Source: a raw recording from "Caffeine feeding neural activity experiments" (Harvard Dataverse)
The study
Five starved (21-23 h), tethered adult female Drosophila with pan-neuronal GCaMP6f and tdTomato were imaged in 4-min trials before, during and after drinking sucrose alone (one fly) or sucrose with 8 (one fly) or 40 mg/ml caffeine (three flies), to follow neural activity and behaviour around feeding. Trials of one fly are repeated measures.

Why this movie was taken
It is a post-feeding trial of the sucrose-only control, starting 24.3 min after the start of the trial in which it was fed 8 mg/ml sucrose. Top: two-photon cross-section of the cervical connective, dorsal up (inferred); axons appear as ellipses, paired giant fibres at the dorsal midline. Top left: GCaMP6f green (calcium), tdTomato magenta (anatomy), not motion-corrected. Top right: motion-corrected GCaMP dF/F, black 0 or less, blue 40%, red 100%, orange 200%, yellow 300%, white 400% or more; F0 from this trial's dim frames; residual motion can mimic signal, mainly at edges. Bottom: side camera, head right, fly on an air-supported ball. 243 frames, 0.986 s each, 0-239.5 s; 0.48 µm/px across (about 0.5 vertically, inferred), side view unscaled. Time averaging blurs legs and ball; steps are unresolved.

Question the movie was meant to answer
After sucrose without caffeine, does calcium signal in the connective change during the trial, where and when, and how does it relate to the fly's visible behaviour?

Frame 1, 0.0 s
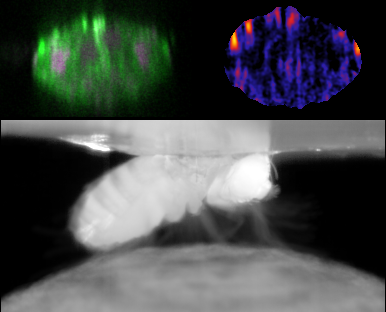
The cervical connective is the fly's neck cable: descending axons carry brain commands to leg, wing and abdominal circuits in the ventral nerve cord, while ascending axons return information about what the body is doing. Each ellipse in the cross-section is an axon or a bundle of them. GCaMP6f brightens when spiking lets calcium in and fades over roughly a second, so each frame pools many spikes; tdTomato marks anatomy independently of activity. Because the driver is pan-neuronal, the signal alone cannot separate descending from ascending axons. This trial asks how connective activity follows behaviour about 24 min after a sucrose meal, without caffeine.

The fly starts out active. Its legs are smeared into faint fans beneath the thorax and ahead of the head, and the ball surface is streaked, so it is probably walking, although single steps cannot be seen. Calcium is raised in selected axons: dorsolateral groups on both flanks reach about 200-300% dF/F and dorsal axons near the midline about 100%, while much of the interior stays near baseline. That roughly bilateral pattern fits a locomotor state, as known from other connective recordings, but the outermost spots lie on the edge, where residual motion could add to them. The abdomen looks full, though one frame cannot attribute that to the meal.

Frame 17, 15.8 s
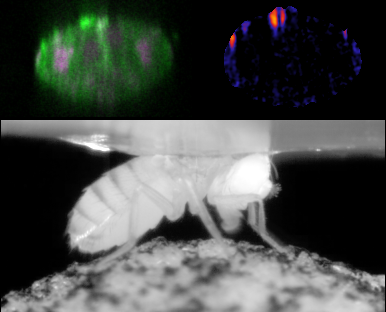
The fly has gone through stop-and-go movement and is now standing, and the connective has switched from widespread, two-sided calcium to a few axons. Around 3 and 8 s the ball slows while the forelegs still sweep; movement resumes at 10.9-12.9 s, when dorsolateral and ventrolateral axons on both flanks brighten. Lateral calcium therefore tends to follow leg and ball movement, probably combining descending drive and ascending feedback, though it is already weak at 4.9 s despite strong blurring, so the match is loose.

At 15.8 s legs and ball are sharp and the interior is nearly silent, yet a closely spaced dorsal pair just to one side of the midline reaches about 200%. The raw GCaMP brightens there too, arguing against mere edge motion. The proboscis appears lowered beneath the head, so these axons might relate to stopping or proboscis movement; one coincidence cannot decide, and giant-fibre identity is not established.

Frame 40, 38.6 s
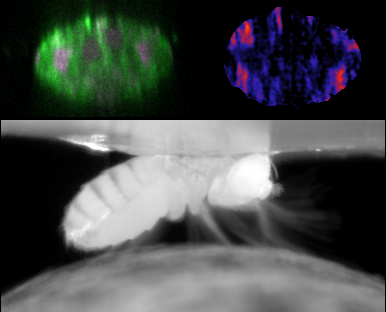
The fly keeps alternating between bouts of movement and pauses, and connective calcium broadly follows. At 19.8 s legs and ball blur with weak, widespread calcium, while the near-still pauses at 23.8 and 30.7 s leave the connective almost silent.

The stop before the second pause engages a dorsal axon beside the midline. It reaches about 200% at 28.7 s, as the ball slows under a foreleg sweep, and still about 100% at 29.7 s as the proboscis comes down. By 30.7 s the proboscis is still lowered but the axon is dark. Holding the proboscis down therefore does not engage it, whereas a brief signal tied to stopping, foreleg movement or the start of extension remains possible.

At 34.6 s the forelegs sweep ahead of the head while the ball moves little. Calcium is then concentrated in one inner dorsolateral axon, near 400% and bright in raw GCaMP while tdTomato is not raised. The same axon was active during the foreleg sweeps at 27.7-29.7 s and rose about a second after the one at 19.8 s, so it probably accompanies foreleg movement.

By 38.6 s the ball is strongly blurred and dorsolateral and ventrolateral axons on both flanks are raised, mostly about 100-150%. Vigorous locomotion thus probably engages a broader set of axons, through motor commands, leg feedback or both.

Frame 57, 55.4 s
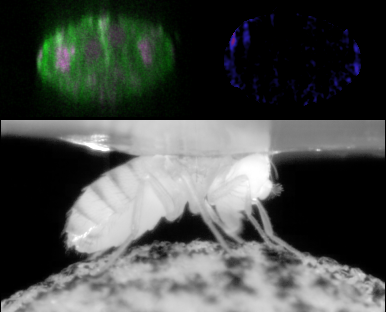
The fly completes another stop-go-stop cycle, and the connective follows with much the same axon map, suggesting a recurring locomotor state. At 41.6 s the fly is nearly still and calcium is low. At 44.5 s some leg and ball movement returns, yet the axons stay weak, so modest movement need not recruit them strongly.

At 47.5 s legs and ball are blurred, but strong calcium is mostly confined to a dorsolateral spot around 300%. By 49.5 s dorsolateral and ventrolateral axons on both flanks have joined in, and at 50.5-52.5 s they are brighter still, with small paired spots deeper in the ventral half. This build-up could reflect sustained firing, growing vigour or leg feedback; its order cannot separate descending from ascending axons.

By 55.4 s the fly stands with sharp legs and the connective is almost silent, consistent with GCaMP decaying once firing drops. The proboscis again appears lowered while the dorsal pair is dark, so this stop with a lowered proboscis does not engage those axons.

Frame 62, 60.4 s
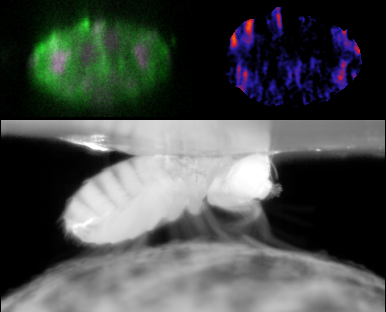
The fly launches another movement bout, and this time the onset shows visible movement leading the connective's calcium. At 56.4 s a foreleg already sweeps ahead of the head while the ball is still and the axons are at their quietest. By 57.4 s legs and ball blur strongly, yet calcium is only weakly raised along the flanks. Dorsolateral and ventrolateral axons on both sides then brighten at 58.4 s and peak around 59.4 s, with some dorsolateral axons above 200%. GCaMP accumulating during sustained firing could produce this lag, as could leg feedback; tissue movement at 57.4 s may also dilute the signal.

At 60.4 s the ball texture sharpens somewhat and the foreleg sweep narrows, but lateral calcium persists. A dorsal axon beside the midline now reaches about 100% and brightens in raw GCaMP. If it belongs to the 15.8 s pair, it is not a stop signal. The proboscis lobe, lowered while the fly stood at 55.4-56.4 s, is no longer visible once movement begins, so the fly has probably retracted it.

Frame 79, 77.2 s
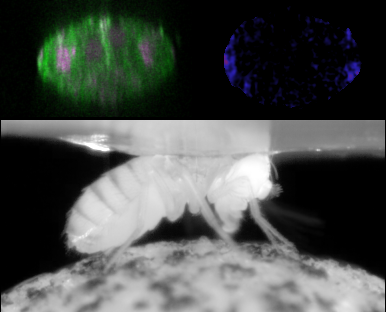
The fly pauses partially, then sustains its longest visible bout so far, and the lateral axons build up with it before nearly falling silent. At 63.3 s the ball slows while a foreleg sweeps widely ahead of the head. Ventrolateral calcium drops, but dorsolateral axons on one flank hold at about 80-100%, shared between the inner and outer axons and far weaker than the single-axon burst at 34.6 s. From 65 s legs and ball blur again. Dorsolateral axons brighten first, then dorsolateral and ventrolateral groups on both flanks climb through 69.3 and 71.3 s, with dorsolateral axons at 200-300% and ventrolateral ones above 100% at 74.2 s. Continued firing, with GCaMP summing across spikes, could sustain this rise, whether from motor drive or leg feedback.

By 77.2 s the supporting legs and ball are sharp and the interior is dark, leaving only weak signal along the outer flanks, where residual motion is a concern. A faint foreleg sweep persists, so foreleg movement alone need not engage the lateral axons; they relate more closely to whole-body locomotion.

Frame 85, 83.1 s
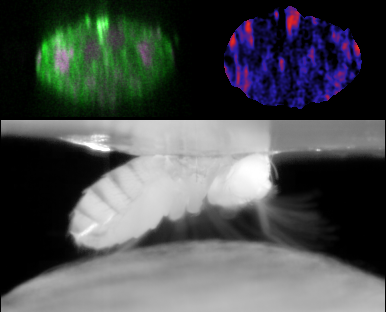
The fly breaks its pause and starts walking again, and its dorsolateral axons respond in the first moving frame. At 78.2 s legs and ball blur while dorsolateral spots on both flanks already reach about 150-200%; one of them climbs to about 300% a second later. The lag seen near 57 s is therefore not a fixed feature of bout onset, although roughly one-second sampling cannot show which comes first. Ventrolateral axons strengthen at 79.2 s. They then weaken, especially on one flank, as the forelegs' forward sweep shrinks at 80-81 s, while dorsolateral calcium persists. The two groups may thus carry different aspects of movement, or one may simply need stronger drive.

By 83.1 s the ball is fully smeared, the forelegs sweep in a wide fan, and weak calcium spreads through the interior. A dorsal axon or small bundle at the midline exceeds 100% and is bright in raw GCaMP. It lies closer to the midline than the dorsal axon at 60.4 s, so more than one dorsal axon can join vigorous movement; their identities remain unknown.

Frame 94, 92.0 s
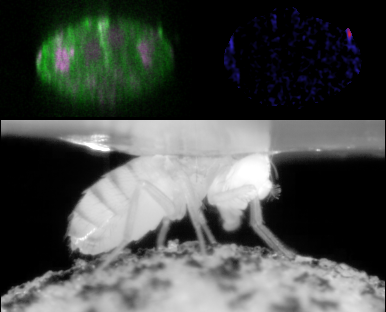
The fly makes another stop-go-stop cycle, and its lateral axons again outlast the peak of ball movement. It nearly stops at 85.1 s, and calcium has already collapsed across most of the connective, within about 2 s. At 86.1 s the ball smears strongly, yet the axons are only faintly raised. Dorsolateral and ventrolateral groups on both flanks then build through 87.1 s to about 70-130% at 89.1 s, with one dorsolateral edge spot near 200%, although the ball texture is becoming clearer. This resembles the lag near 57 s: GCaMP summing over sustained firing could produce it, as could leg feedback or drive unrelated to ball speed.

The dorsal axon at the midline fades after 83.1 s and stays weak at 87-89 s, so it does not simply report locomotion.

By 91.0 s a foreleg still sweeps, but lateral calcium has mostly faded. At 92.0 s the fly stands with its proboscis lowered and the interior is silent. The edge spot that peaked at 89.1 s remains near 100%, with a matching raw GCaMP streak; tissue is back near its resting position and tdTomato there is unchanged, so this is probably calcium.

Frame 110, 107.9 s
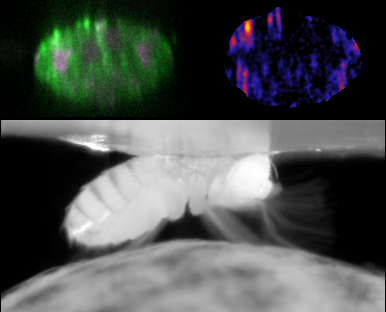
The fly makes two brief movement bouts that barely engage the lateral axons at first, stands, then starts a bout that recruits them strongly. At 95.0 and 100.0 s legs and ball blur, but most axons stay weak. In the second bout dorsolateral and ventrolateral groups do rise, to about 60-90%, a second later at 100.9 s, so brief firing and GCaMP lag explain part of the mismatch. One dorsolateral edge spot lasts from standing at 92.0 s into movement, reaching about 200% at 95.0 s, so it is not locked to walking; it also brightens in raw GCaMP with tdTomato nearly unchanged.

At 104.9 s the connective is almost silent despite a foreleg sweep. A rounded lobe beneath the head, absent at 102.9 s with the neighbouring foreleg similarly placed, is visible again and is probably the lowered proboscis.

By 107.9 s vigorous movement accompanies ventrolateral calcium on both flanks and much stronger dorsolateral calcium on one, near 300%. This asymmetry might reflect turning, but the ball's direction is unresolved. A dorsal axon beside the midline also exceeds 100%, again during movement.

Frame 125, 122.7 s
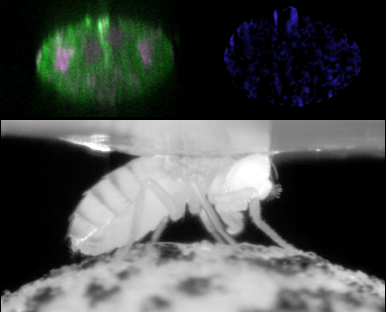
The fly ends its vigorous bout, pauses, walks again, then holds the ball still while sweeping its forelegs in front of its head, and its lateral axons separate across these acts. At 110.8 s blurred legs and ball accompany dorsolateral and ventrolateral calcium on both flanks, so the earlier one-sided bias has lessened. By 112.8 s the fly is nearly still and the connective almost silent, implying that firing fell quickly enough for GCaMP to clear within about 2 s.

Walking resumes at 114.8 s with both groups raised. At 118.8-119.8 s the ball is sharp while the forelegs, lifted off it, fan beside the eyes and antennae, probably grooming or rubbing. The outer dorsolateral axons fall to about 40-50%, yet one inner dorsolateral axon climbs to 200 and then 320%, bright in raw GCaMP without a tdTomato rise. It thus follows foreleg movement even without walking; ascending neurons active in walking, pushing and foreleg grooming are known (PMC10076225).

At 122.7 s the fly stands with a sharply resolved proboscis under its head. Lateral axons are quiet, but two dorsal spots remain at about 70% and 40%. Dorsal calcium was also raised during the preceding movement and was dark at 112.8 s with a blurred lobe lowered, so a consistent proboscis link still fails.

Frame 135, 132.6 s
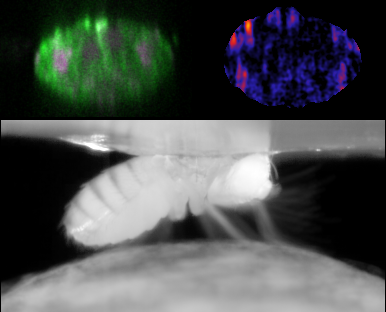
The fly dissociates foreleg movement, proboscis lowering and walking within about 10 s, and a different axon set is active in each. A brief movement at 124.7 s recruits little calcium. From 127.7 to 129.6 s the ball is still while the forelegs sweep ahead of the head, perhaps rubbing or grooming. The inner dorsolateral axon reaches about 200% at 128.7 s with the ventrolateral axons quiet; the connective shifts, but raw GCaMP brightens while tdTomato does not, so this repeats the foreleg-linked response seen near 119 s.

At 130.6 s, still standing, the fly lowers its proboscis, blurred as if moving. A closely spaced dorsal pair beside the midline reaches about 130-150%, with brighter raw GCaMP, while lateral axons stay quiet. This repeats the 15.8 s pattern: these axons might carry a brief signal during particular extensions, explaining the dark pair in other lowered-proboscis frames.

By 132.6 s vigorous movement returns with two-sided lateral calcium, strongest dorsolaterally on one flank. The weaker dorsal spots are now spread from beside the midline to the midline itself, so several distinct dorsal axons are involved.

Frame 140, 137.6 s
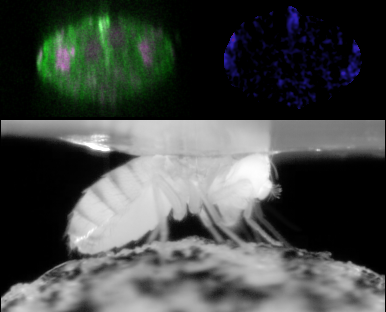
The fly ends its bout, and its lateral axons switch off in sequence rather than together. While legs and ball stay blurred, ventrolateral calcium on both flanks is strongest at 133.6 s. One dorsolateral spot exceeds 300% at 134.6 s, when the connective also shifts, so motion may contribute.

By 136.6 s the ball is nearly still but the forelegs sweep ahead of the head. Ventrolateral axons are mostly quiet, yet outer dorsolateral spots remain at about 160% on one flank and 90% on the other. These spots could follow foreleg movement, or simply clear more slowly after stronger firing. When the foreleg sweep nearly stops at 137.6 s, they collapse, leaving only weak flank signal. Ventrolateral axons thus probably track whole-body locomotion more closely than these outer dorsolateral ones do.

The standing fly again shows a lobe under its head, probably the lowered proboscis, but the dorsal midline axons are only faintly raised. Proboscis lowering alone therefore does not strongly engage the pair seen at 130.6 s, though a brief signal during extension remains possible.

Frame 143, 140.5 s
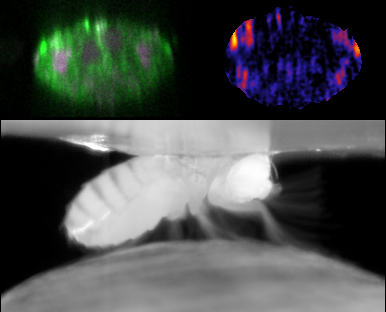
The fly launches another vigorous bout, and its lateral axons follow visible movement with a build-up over about two seconds. At 138.6 s ball and legs already blur, but calcium is only weakly raised along the flanks, with one dorsolateral group near 100%. Tissue shift smears both GCaMP and tdTomato there, so some signal may be diluted. By 139.5 s dorsolateral and ventrolateral axons on both sides have brightened, and at 140.5 s the strongest dorsolateral spot reaches about 300%, with ventrolateral groups at about 100%. This repeats the lag near 57 and 86 s, consistent with GCaMP summing over sustained firing or with leg feedback joining motor drive.

The lobe under the head fades at 138.6 s and is gone by 140.5 s, so the fly probably retracts its proboscis as it starts walking. A dorsal axon at about 100%, bright in raw GCaMP, lies farther from the midline than the faint signal at 137.6 s, supporting distinct dorsal axons with different behavioural links.

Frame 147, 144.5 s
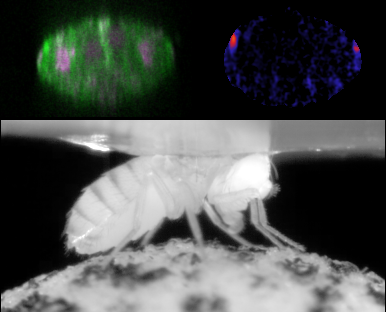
The fly brakes from its vigorous bout to a stand and lowers its proboscis, and the axons' calcium outlasts ball movement before fading unevenly. At 142.5 s the ball is already slowing, but dorsolateral and ventrolateral axons on both flanks stay raised. By 143.5 s the ball is still and one foreleg is finishing its sweep; most ventrolateral signal is fading to a few spots, while outer dorsolateral spots hold at about 200-250%.

At 144.5 s all visible legs are sharp and the interior is silent, yet those outer spots remain at about 140% on one flank and 90% on the other. The connective is back near its resting position, and raw GCaMP there is still high while tdTomato is unchanged, so this is calcium and not tissue motion. Because the forelegs are now still, slow clearance after stronger firing is the simplest reading.

The lobe under the head emerges blurred at 142.5 s, descends, and is sharply resolved by 144.5 s, yet the dorsal midline pair never brightens strongly. If that pair has any link to extension, it accompanies only some extensions.

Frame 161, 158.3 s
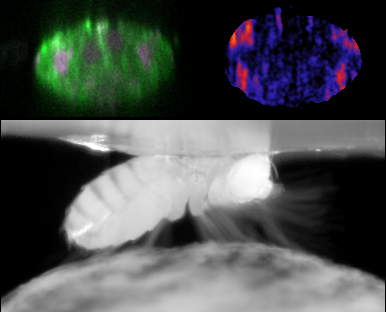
The fly stands, makes a moderate bout, nearly stops and launches a vigorous bout, and its lateral axons are recruited to different degrees each time. At 146.5 s the unchanged stance leaves the connective almost silent and the dorsolateral edge spots gone, supporting slow calcium clearance at 144.5 s. The proboscis is still lowered with the midline pair dark, so holding it there does not engage those axons.

By 149.4 s the fly is moving and both flanks reach about 70-90%, but at 151.4 s calcium is already weak although the ball still blurs. Firing probably falls before movement ends. At 153.4 s the ball is sharp, and one edge spot persists weakly during a foreleg sweep.

At 156.4 s the ball smears fully. Dorsolateral and ventrolateral calcium is stronger by 158.3 s, at about 100-170%, though ball texture is clearer, consistent with GCaMP summation or leg feedback. A dorsal axon beside the midline brightens in raw GCaMP in both frames, again with vigorous movement.

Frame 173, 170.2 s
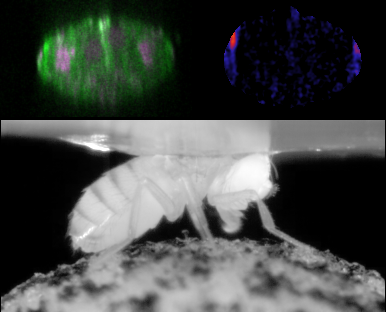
The fly sustains its longest bout yet, then stops, and the lateral axons hold calcium for most of it before switching off in stages. From 158.3 to 164.3 s legs and ball stay blurred, while dorsolateral axons remain at about 100-230% and ventrolateral groups on both flanks at about 100%. Because GCaMP would otherwise fade within seconds, this plateau implies continued firing, not just a burst at onset.

Ventrolateral calcium weakens from 166.3 s and has roughly halved by 168.2 s, although the fly still moves; the outer dorsolateral spots stay near 240% on one flank and 150% on the other. Ventrolateral firing thus probably drops as the bout wanes, before standing.

By 170.2 s the fly stands with its proboscis lowered, and only fading outer dorsolateral spots remain, at about 130% and 70%. Tissue is back at rest and tdTomato there is unchanged, so this is calcium clearing slowly. The dorsal axons are weak, although a raw streak at the midline looks bright; that streak is also bright at rest and is not by itself a sign of firing.

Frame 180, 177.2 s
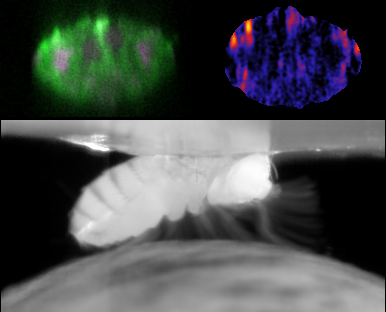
The fly stands for about two more seconds, then starts another vigorous bout and recruits its lateral axons unevenly. Between 170.2 and 171.2 s the stance is unchanged, yet the dorsolateral edge spots collapse, supporting calcium clearance after firing ended. By 172.2 s the connective is almost silent with the proboscis still lowered; a foreleg is just beginning to blur.

By 174.2 s the fly is moving, the lobe under the head is gone, and dorsolateral axons on one flank reach about 300%. The abdomen is briefly curled down in this frame and straight again at 175.2 s, so bending does not suppress these axons. That flank's ventrolateral group also leads, and small paired spots near the midline are raised. The bias persists through 177.2 s as weaker signal spreads along the other flank, so drive or leg feedback is probably unequal; turning might explain it, but is unresolved. Ball texture is clearer at 174-175 s than at 176-177 s while these axons stay active, so they do not track its speed second by second.

At 176-177 s dorsal axons beside the midline rise to about 90-100% as ball blur intensifies, again during movement. Faint widespread interior signal may partly reflect tissue motion.

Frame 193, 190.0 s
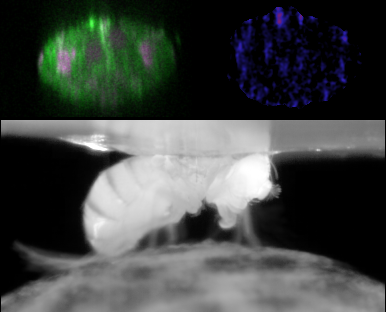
The fly winds down its bout while bending its abdomen and extending a hindleg behind it, and its lateral axons stay active until the forelegs' forward sweeping ends. From 177.2 to 186.1 s dorsolateral axons on one flank stay at about 200-300%, with a smaller edge group on the other and weaker ventrolateral signal, although ball and foreleg blur vary. This again suggests continued firing not matched to ball speed.

The abdomen curls downward by 184.1 s, straightens at 186.1 s and is curled again at 188.0 s. A hindleg already trails behind the abdomen from about 179 to 185 s. The dorsolateral axons are active throughout, so neither posture nor hindleg movement by itself silences them. At 187.1 s the proboscis is down while the forelegs still sweep and dorsolateral calcium is about 150-200%. By 188.0 s the foreleg sweep has faded and lateral calcium has dropped sharply, although the ball still blurs.

At 190.0 s the ball remains blurred, a hindleg sweeps behind the curled abdomen, possibly grooming or pushing the ball, and the connective is nearly silent. Loss of foreleg stepping therefore fits the lateral silence better than hindleg use does. One dorsal axon beside the midline is rising, at about 70%.

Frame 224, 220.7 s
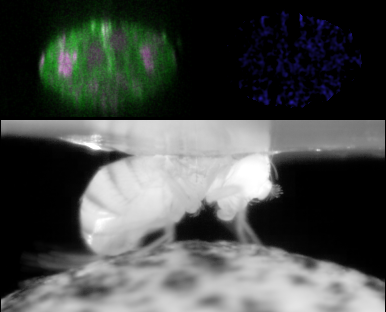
The fly has changed state: it holds its abdomen curled, with hindlegs repeatedly sweeping behind it and the forelegs kept beneath the head, and its lateral axons no longer respond strongly even when the ball moves. Legs and ball blur at 195.0 s, but flank calcium reaches only about 70%. At 199.9 and 205.9 s the ball smears heavily with the connective almost silent. The tissue has shifted by about 4-5 pixels, but raw GCaMP and tdTomato at the lateral axons match their standing levels, so the silence is genuine. These axons therefore probably track coordinated walking with foreleg stepping, while the ball may now be pushed by the hindlegs or moved by grooming; ball pushing and hindleg grooming are recognised as separate acts in tethered flies (PMC10076225).

One dorsal axon or bundle beside the midline instead pulses. It is near 90-100% at 191-196 s, dark at 199.9 s, then flickers on and off every few seconds, peaking at about 140% at 211.8 s and 130% at 215.7 s, with matching raw GCaMP, and falling dark at 217.7 and 220.7 s. The tissue is nearly stationary between on and off frames, so motion does not explain the pulses. The 211.8 s peak comes while the ball is almost still. Hindleg sweeping and abdominal bending persist when the axon is dark, so neither alone explains it.

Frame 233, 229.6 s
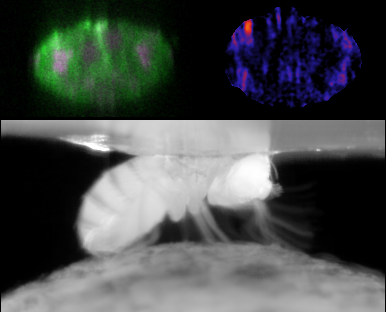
The fly leaves its curled-abdomen, hindleg-sweeping state and returns to vigorous movement with the forelegs ahead of the head, and its lateral axons are recruited again. From 221.7 to 226.6 s the hindlegs still sweep behind the abdomen and the ball blurs, yet the flanks stay silent. At 227.6 s leg movement broadens and one inner dorsolateral axon reaches about 90%. It peaks near 400% at 228.6 s, with the abdomen still curled but the forelegs now sweeping forward, while the ventrolateral groups reach only about 60-90%. By 229.6 s the hindleg sweep has gone and the abdomen is less tightly curled; that axon is still at about 150%, with ventrolateral groups near 80%. The earlier silence was thus reversible and specific to that behaviour, not lasting loss of responsiveness, supporting a link to foreleg stepping and coordinated walking.

Before this switch, the proboscis probably extends well below the head at 221.7 and 226.6 s. A dorsal axon beside the midline is raised to about 60%, darkens at 223.7 s, then reaches about 70-90% at 225.6-226.6 s, with matching raw GCaMP. Some extensions may therefore engage it, but foreleg movement overlaps and the match is imperfect.

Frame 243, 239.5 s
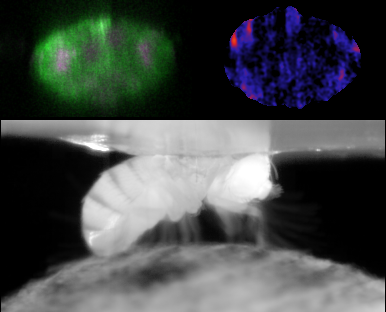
The fly stops, walks once more, then shifts posture, and its lateral axons follow each change. By 231.6 s it stands with its proboscis lowered, and calcium has collapsed within about 2 s; the dorsal midline axons stay weak, so holding the proboscis down again fails to engage them.

By 234.6 s legs and ball blur, the proboscis lobe is gone and the abdomen has straightened. Dorsolateral and ventrolateral axons on both flanks are raised, and the outer dorsolateral spots reach about 250% on one flank and 180% on the other by 237.5 s, consistent with sustained firing. At 238.5 s the proboscis is down while the forelegs still sweep. At 239.5 s the abdomen curls and faint hindleg blur appears behind it; lateral calcium declines despite continued movement, perhaps a return toward the earlier curled-abdomen state.

Across this trial, lateral calcium rises and falls repeatedly with coordinated walking, without an obvious overall drift; the dorsal axons remain unassigned. One sucrose-fed fly cannot show whether the meal shaped this, or separate motor commands from leg feedback.

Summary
The neck connective links the brain with the leg, wing and abdominal circuits of the ventral nerve cord. GCaMP6f reports calcium entering its axons as they fire, pooled over about a second. This fly alternated walking-like bouts with standing for the first three minutes. Dorsolateral axons on both flanks, often joined by ventrolateral ones, rose to about 100-300% dF/F during bouts (0, 52.5, 74.2, 132.6 s). They fell nearly silent within about 2-3 s of stopping (55.4, 77.2, 112.8, 231.6 s). The plateau at 158-164 s implies sustained firing, since GCaMP would otherwise fade. One inner dorsolateral axon also reached 200-400% while the ball was nearly still and the forelegs swept before the head (34.6, 119-120, 128.7 s). From about 188 to 227 s the fly kept its abdomen curled, swept its hindlegs and stopped sweeping its forelegs forward; lateral calcium stayed weak even when the ball moved. Forward foreleg movement then recruited those axons again (228.6-237.5 s). Several distinct dorsal axons near the midline signalled more irregularly, and I could not assign them to one behaviour.

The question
Partly answered. Calcium does change: dorsolateral and ventrolateral axons on both flanks rise with vigorous bouts (49.5-52.5, 69.3-74.2, 158.3-164.3 s) and collapse on standing (16.8, 55.4, 146.5, 172.2 s), with no obvious overall drift. Until 190 s, lateral calcium correlates with ball blur at about 0.6-0.7, best with calcium 0-1 s after the ball. The match is loose: ball movement at 95.0 and 205.9 s recruited little, and calcium sometimes rose a second or two late (57-59, 86-89, 138-140 s) but not at 78.2 s. The same fly 19 min earlier, and more weakly an unfed fly, show calcium following movement too, so the coupling need not depend on the meal. Pan-neuronal labelling cannot separate commands from feedback, blur hides steps and turning, and one sucrose-fed fly cannot show what sucrose contributed.

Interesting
1. The lateral axons do not act as one group. Ventrolateral calcium follows the ball most closely (0-1 s), outer dorsolateral calcium lags by about 1 s and outlasts stopping (143.5-144.5, 168.2-170.2 s), and the inner dorsolateral axon follows foreleg sweeps without walking. Outer signal persists after tissue has returned to rest, so motion does not explain it; slower calcium clearance might. Foreleg-linked ascending neurons are known (PMC10076225), but this axon's identity is a guess. Confidence is moderate in the patterns, low in the cause. Test: fast imaging of separate descending and ascending driver lines with foreleg tracking.

2. During abdominal curling and hindleg sweeping, lateral axons stay at standing level while one dorsal axon or bundle pulses to about 110-140% (210.8-215.7 s). Hindleg grooming, ball pushing or another posterior programme may use different axons from walking. Curling and hindleg movement at 179-185 s left the lateral axons active, so the loss of foreleg stepping may matter more. Confidence is high for the lateral silence, low for the dorsal link. Test: high-speed leg tracking, then evoke grooming by dusting the abdomen.

3. The fly usually lowers its probable proboscis when it stands (122.7, 144.5, 170.2 s) and seems to retract it when walking. This may reflect competition between feeding-related and locomotor programmes. Confidence is moderate for the association, since it is also lowered during movement (187.1, 221.7-226.6, 238.5 s). Dorsal axons flared around only a few of these extensions (15.8, 28.7-29.7, 130.6 s). Test: film the proboscis in unfed and fed flies, and silence stopping or proboscis motor circuits.

